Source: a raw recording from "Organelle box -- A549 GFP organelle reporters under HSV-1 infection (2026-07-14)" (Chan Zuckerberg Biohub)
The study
Live A549 human lung adenocarcinoma cells, each well carrying one GFP-tagged organelle marker, were left uninfected or given mCherry-tagged herpes simplex virus 1 (HSV-1) at MOI 3 and imaged on a spinning-disk confocal every 3 h.

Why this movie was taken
It is one of 32 infected fields (wells C1, D1) filmed with this marker, alongside 16 uninfected fields (wells A1, B1), so that organelles, cell shape and nuclei can be compared with and without virus. It was not chosen for what it shows and may be uneventful. Four panels show one field: top left, GFP-tagged NCLN (endoplasmic reticulum marker), a maximum projection that may miss part of the cells' depth; top right, label-free phase, one plane; bottom left, the virus's mCherry, which fills infected cells, one plane; bottom right, Hoechst (DNA), one plane. There are only 6 frames, at 0, 3, 6, 9, 12 and 15 h after virus was added; 0.351 µm per pixel. Cells can move, divide or detach unseen between frames. Contrast is fixed, with gamma 0.7 for fluorescence; the brightest parts can saturate. Bleaching, drift and focus are not corrected.

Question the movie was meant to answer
Do the ER marker, cell shape, nuclei and viral mCherry signal change over 15 h after virus is added, and if so when and in which cells?

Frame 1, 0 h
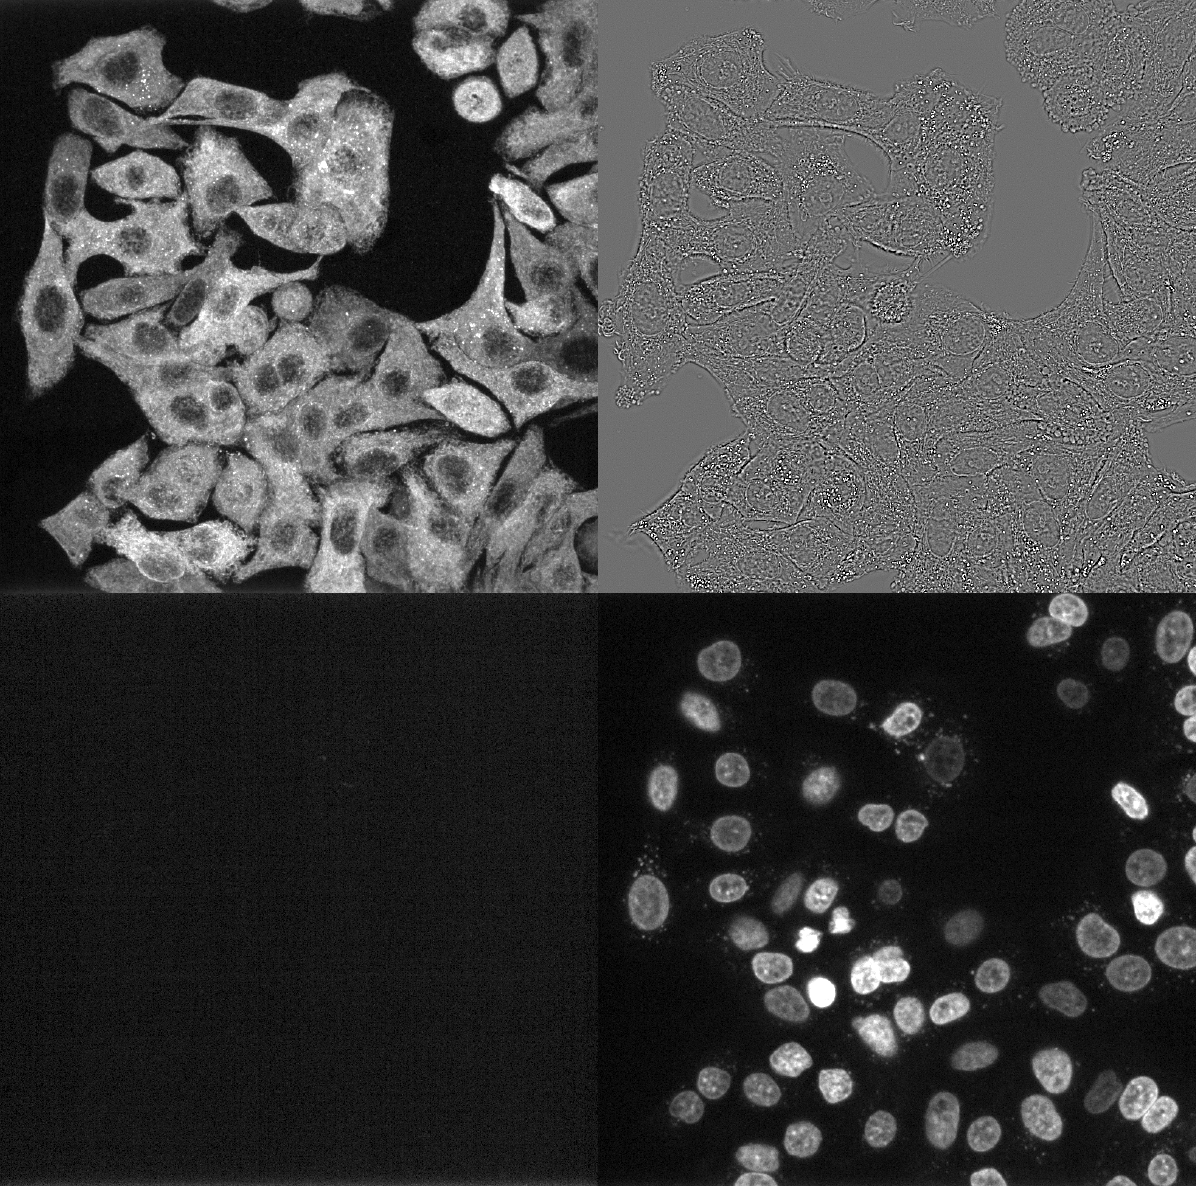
These A549 lung epithelial cells carry GFP on NCLN (nicalin), an ER membrane protein that works with the translocon as membrane proteins are made. The ER spreads through the cytoplasm and is continuous with the nuclear envelope, so NCLN fills each cell body, leaves the nucleus dark and outlines some nuclei with a thin rim. Brighter puncta in some cells may be local ER accumulations or the tag in other compartments.

HSV-1 depends on both nucleus and ER: in other work its capsids dock at nuclear pores, viral DNA replicates in compartments that push host chromatin aside, new capsids leave through the nuclear envelope, and viral glycoproteins are made at the ER. At MOI 3, random delivery would leave only about 5% of cells without an infectious particle, although they need not all progress together.

At 0 h the cells show no sign of viral gene expression. mCherry is at background, which does not exclude virus already bound or entering. Most cells are spread and in contact, bordering open gaps, with smooth oval nuclei and textured chromatin. A few rounded cells and compact, very bright nuclei probably reflect ordinary division or death, since virus has only just been added. This is the baseline for each cell's later change.

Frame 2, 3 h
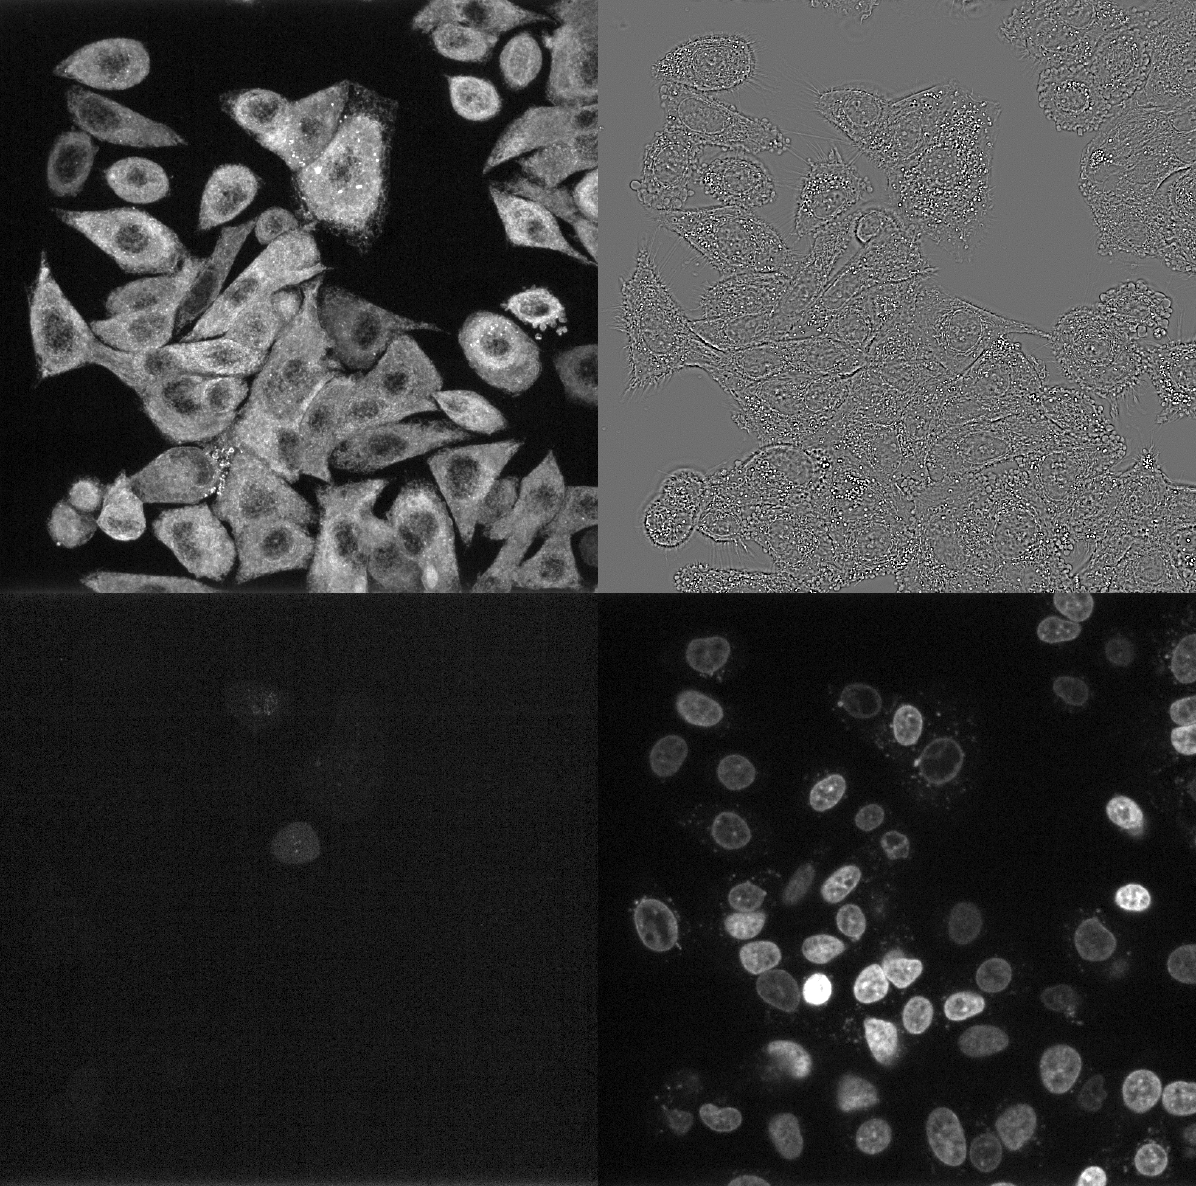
The infection has reached detectable reporter expression in only a few cells: one compact cell just below the upper cluster fills weakly with viral mCherry, two at the upper gap are fainter, and a lower-left pair barely clears background. Other cells may be infected but below detection.

The cell sheet is also loosening. NCLN-filled bodies have shortened and separated, retraction fibres mark some edges, and the area they cover falls from about 70% to 57% of the field. Cells in the uninfected wells spread over this interval instead, so the retraction goes with virus exposure rather than imaging alone, although it extends well beyond the mCherry-positive cells.

In the upper spindle cell, Hoechst has left the nuclear centre for the edge. This fits chromatin moving outward as viral compartments form, which in Vero cells begins at about 2 to 4 h [PMC6832731], though focus could contribute. The larger upper cell's nucleus was already dim-centred at 0 h, so its change is smaller. NCLN shows no comparably clear ER rearrangement.

The condensed DNA pair in the central cluster has become two ordinary nuclei, probably a completed division. At the right-hand gap, a shrunken, blebbing cell with bright, compact DNA is probably dying, yet shows no mCherry; its DNA was already bright at 0 h.

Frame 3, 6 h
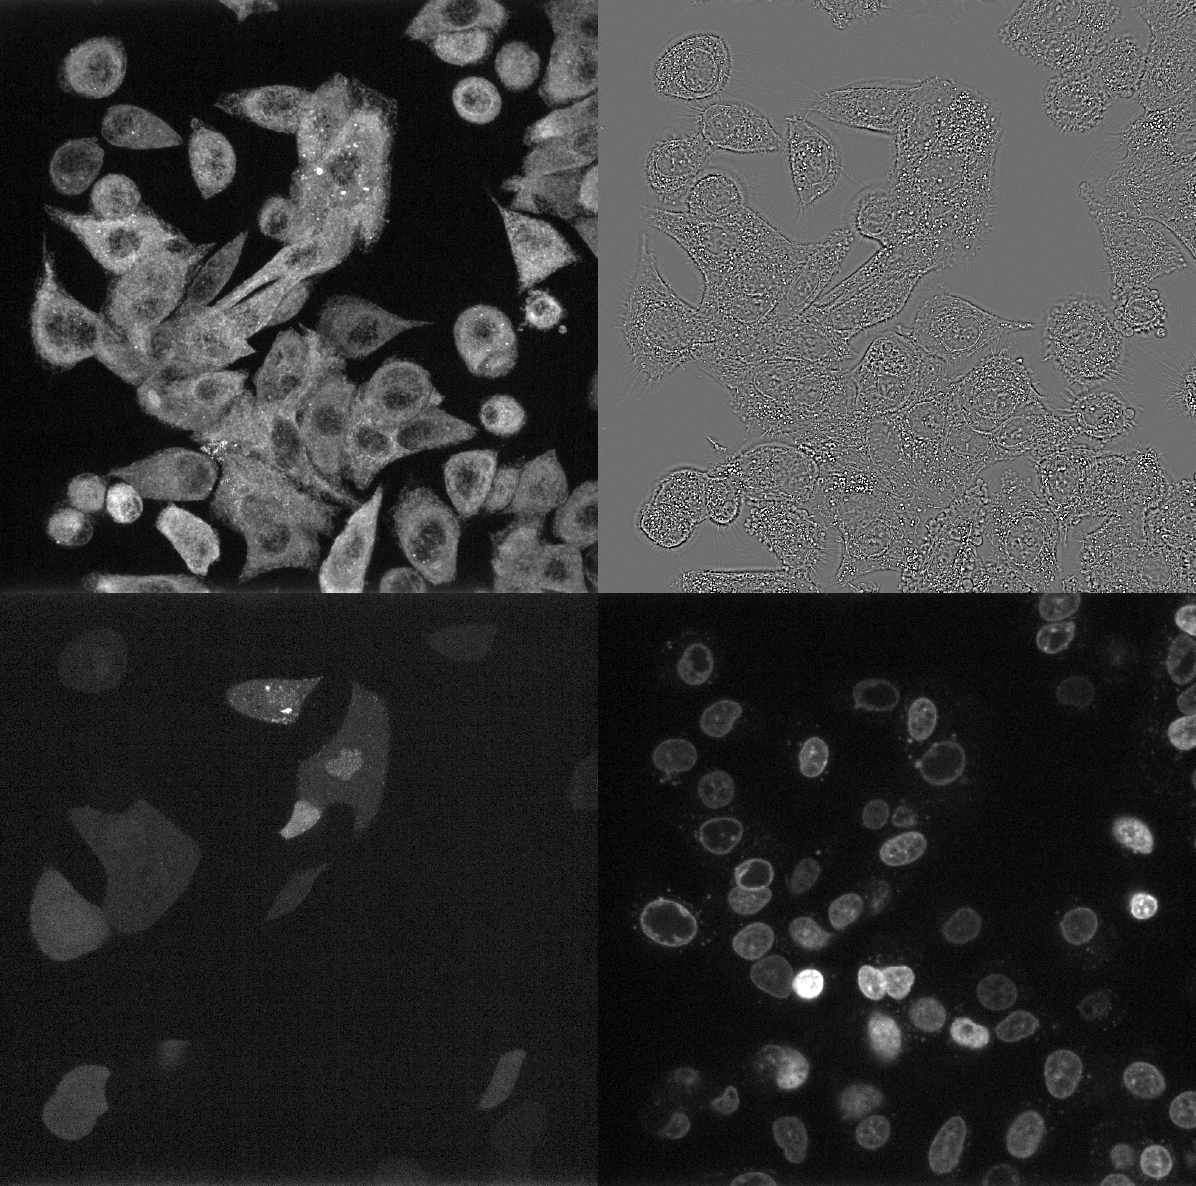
The infection has moved into productive gene expression in a larger minority of cells: viral mCherry now fills roughly a dozen to different depths, so cells are progressing out of step. In other work, onset differs between cells by more than 3 h even at MOI 5 [PMC5671993]. The two faint upper cells have brightened, one with a patch of mCherry inside its nucleus. The compact early cell is brighter still but has narrowed to a wedge less than half its earlier area in this plane.

Nuclei are changing with it. The large cell at the left edge, its mCherry-positive neighbours and the upper pair now have Hoechst confined mostly to a rim, with clumps against the envelope. Uninfected wells show no such nuclei, which supports expanding viral replication compartments pushing host chromatin outward, rather than a focus effect. Most mCherry-negative nuclei keep textured interiors.

NCLN still spreads through the cytoplasm of most positive cells, so chromatin usually changes before the ER. One rounded, mCherry-positive cell at the lower left is an exception, with NCLN packed to one side. Rounding matches the reporter less closely: a spindle cell near the right-hand gap has rounded without detectable mCherry, perhaps infected but below detection, while several positive cells stay spread. One mCherry-positive area spans adjacent nuclei, and fusion cannot be told from touching cells.

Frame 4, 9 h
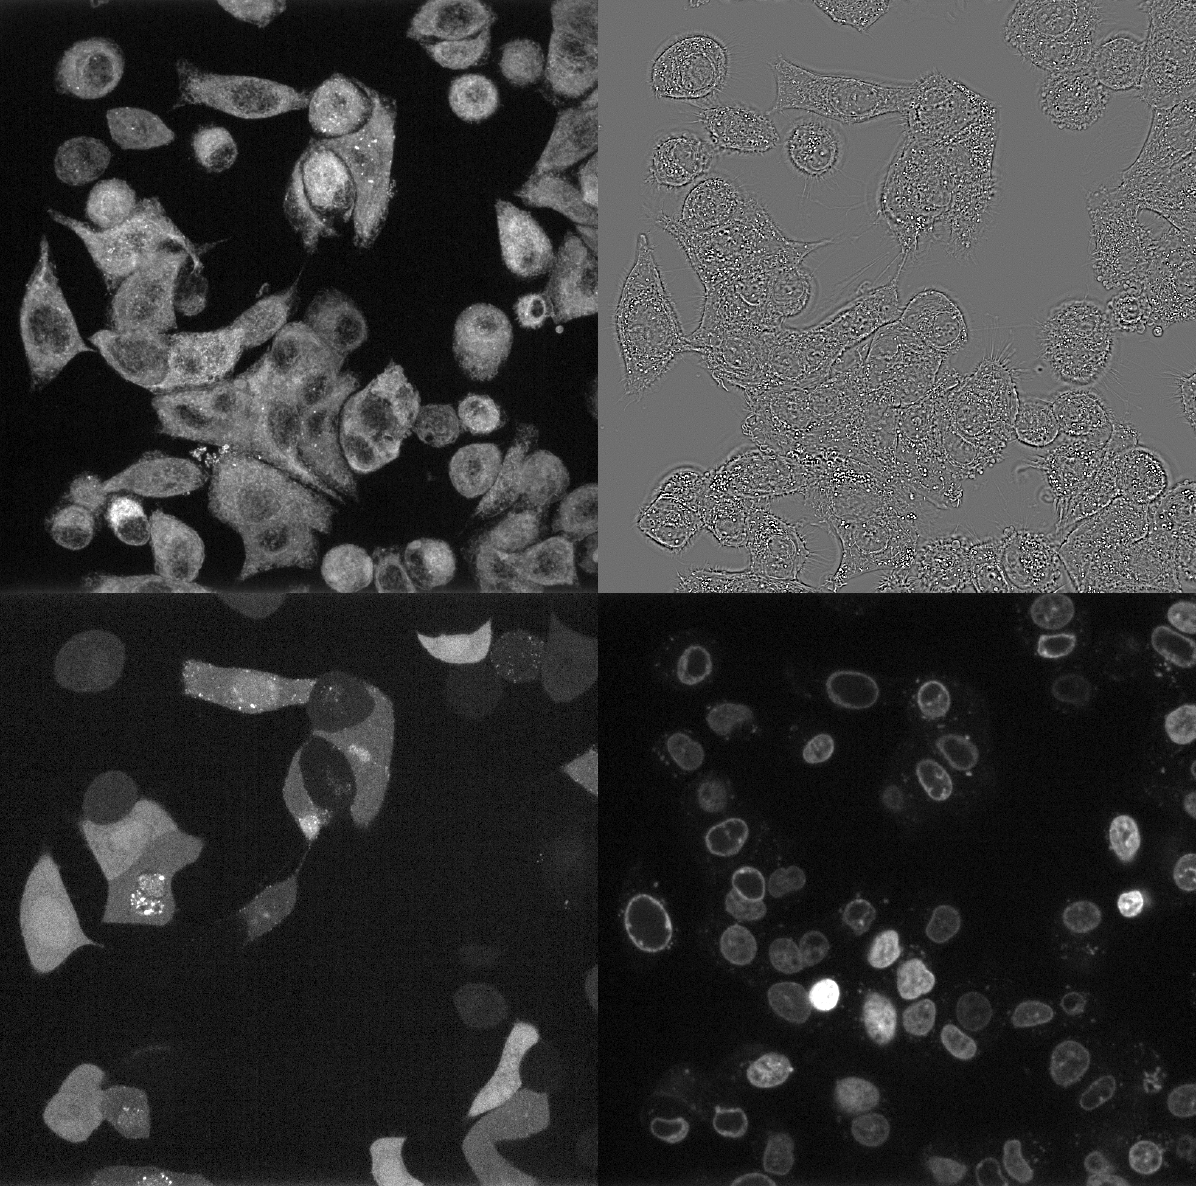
The infection is now expressing strongly across a wider set of cells, with about 20 of some 47 nuclei mCherry-positive. mCherry has deepened in the left-edge cell and its neighbours and in the upper-right and lower-right cells that were weak at 6 h, and newly reaches others beside them. The spindle cell that rounded at the right-hand gap now fills weakly, so it was probably infected when it rounded. Of the compact early cell only a small mCherry-rich remnant is visible under the upper cluster. Most of the central cluster still shows none and keeps textured chromatin. The left-hand positive area now has two sharply bounded mCherry levels, suggesting touching cells rather than fusion.

Rim-restricted Hoechst marks more mCherry-positive nuclei, and the upper spindle cell's nucleus looks larger, consistent with replication compartments still expanding. A neighbour of the left-edge cell gathers mCherry in its nucleus and in bright puncta beside it, perhaps aggregates or vesicles.

The ER is reorganising in more infected cells: at the lower left, a second cell packs NCLN into a bright cap beside a rim-stained nucleus. A rounded upper-left cell shows a similar cap without clear mCherry, and a two-nucleus cell beside the central cluster has coarse NCLN while still negative. Either rounding alone produces such changes or the ER alters before the reporter is detectable.

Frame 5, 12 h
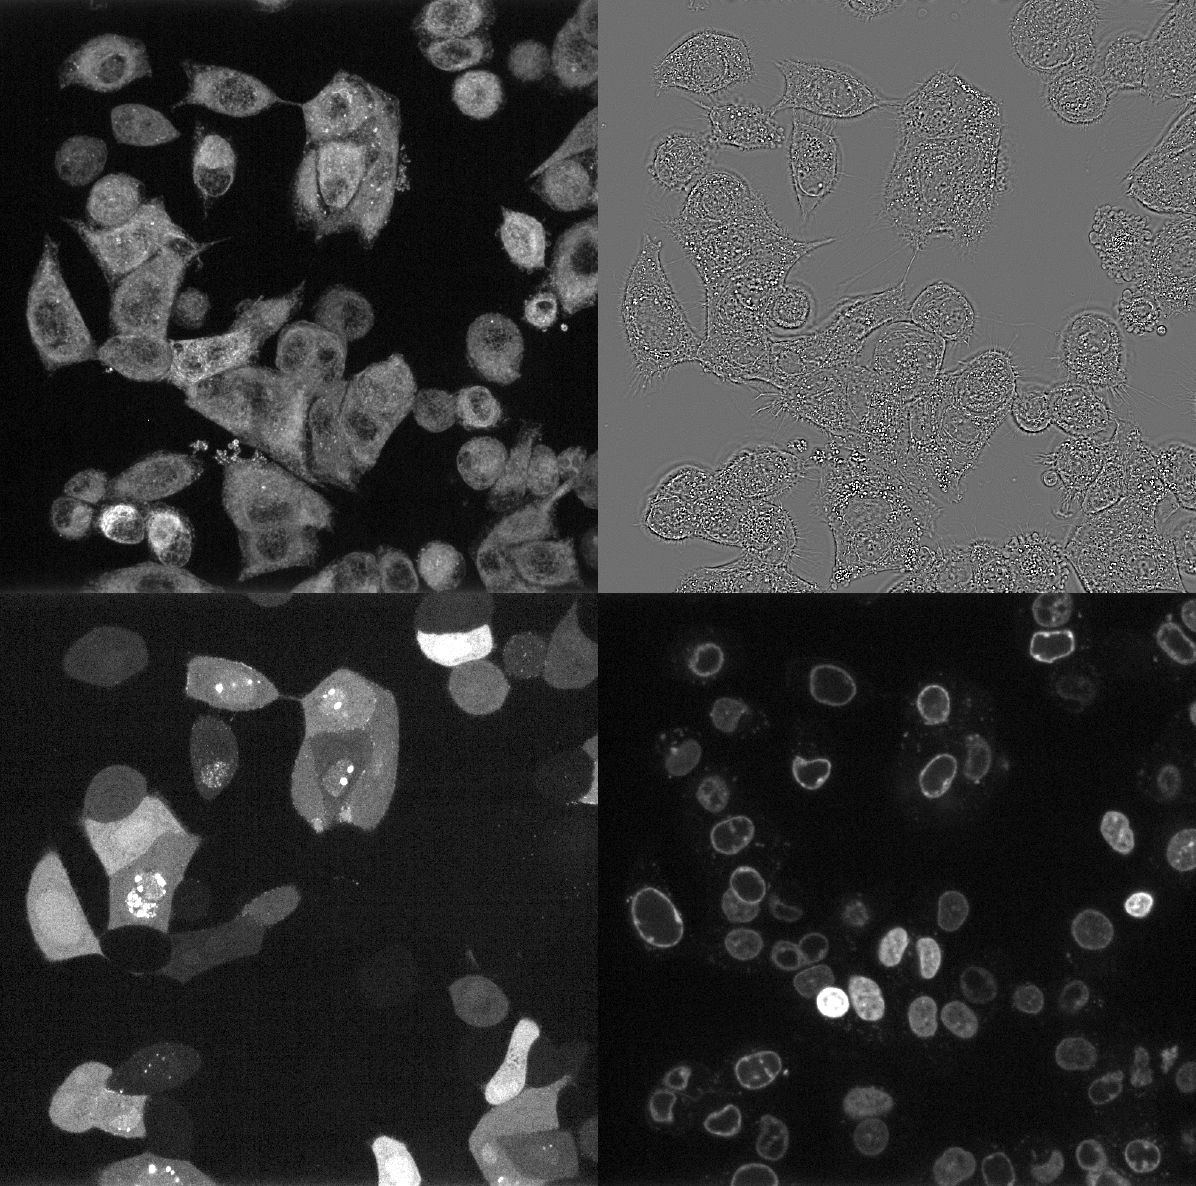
The infection is advancing in cells that lagged at 9 h, and mCherry now marks about two thirds of nuclei. In the upper cluster, two dim cells now fill with viral mCherry and have bright foci in their rim-stained nuclei. The spindle cell has similar nuclear foci, while most of its scattered puncta have gone. These foci could mark viral protein gathering at replication or assembly sites, or reporter aggregates; mCherry alone cannot separate these.

The upper-left cell with the NCLN cap now shows mCherry, a speckled nucleus and a Hoechst rim indented on one side, so its cap formed before its reporter was detectable. The two-nucleus cell whose NCLN had coarsened turns weakly positive too, and both its nuclei gain Hoechst rims together, as expected if they share one infected cytoplasm. The capped cell has also elongated, and a rounded infected neighbour has lengthened again with little gain in area, so rounding need not progress steadily.

At the lower left, a further cell has packed NCLN beside its nucleus with mCherry barely above background, perhaps because ER rearrangement can precede strong reporter expression. At the right, an mCherry-negative cell has begun to bleb over most of its surface. Much of the central cluster remains negative with textured nuclei.

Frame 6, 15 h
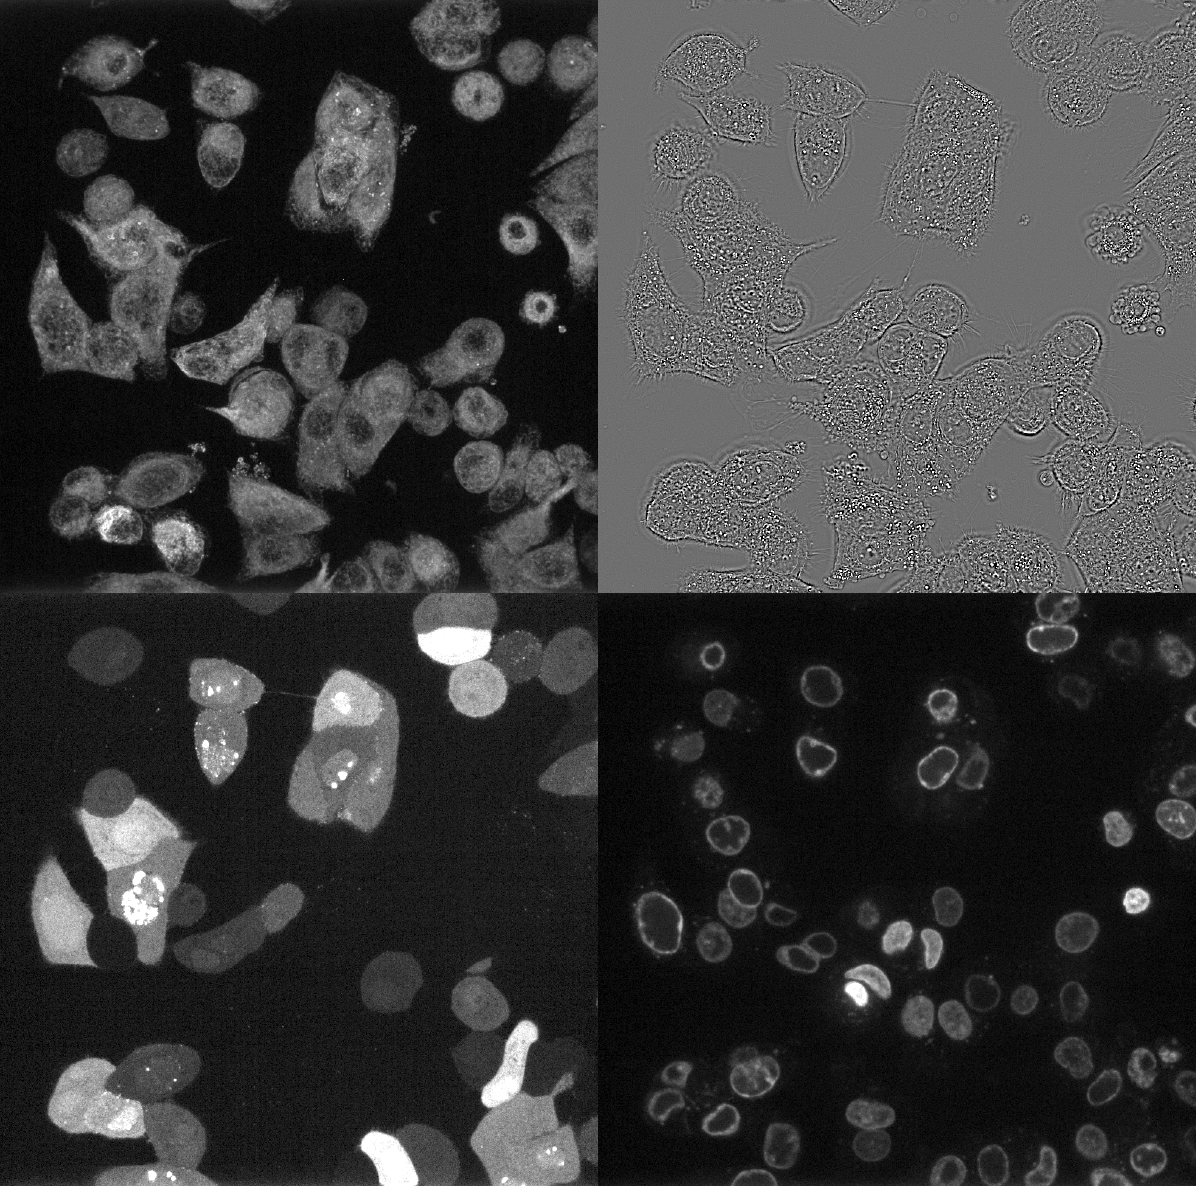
The infection is now deepening more than spreading: the share of mCherry-positive nuclei stays near 70%, while the brightest cells intensify. At the lower left, the cell that had packed its NCLN beside the nucleus at 12 h now clearly fills with mCherry, supporting the idea that ER rearrangement can precede strong reporter expression. The upper-left cell also brightens and gains nuclear and scattered foci; its NCLN cap is dimmer but still lies opposite the nucleus, so this ER arrangement has lasted since 9 h.

Inside the central cluster, a cell whose nucleus already had a Hoechst rim, with only a trace of mCherry at 12 h, now fills weakly, so absence of reporter there partly meant delay. The uppermost cell of the upper cluster now has a larger nuclear mCherry patch, perhaps from merging foci, and the left-edge cell's neighbour holds large bright clumps in and beside its nucleus.

Some loss of shape still occurs without reporter. A broad central cell has rounded up, leaving a tail. The very bright, round nucleus present there since 0 h is now smaller and lies inside the curve of a crescent-shaped one, possibly a dying cell pressing on, or engulfed by, its neighbour. The right-hand mCherry-negative cell that was blebbing at 12 h has rounded up and is probably dying.

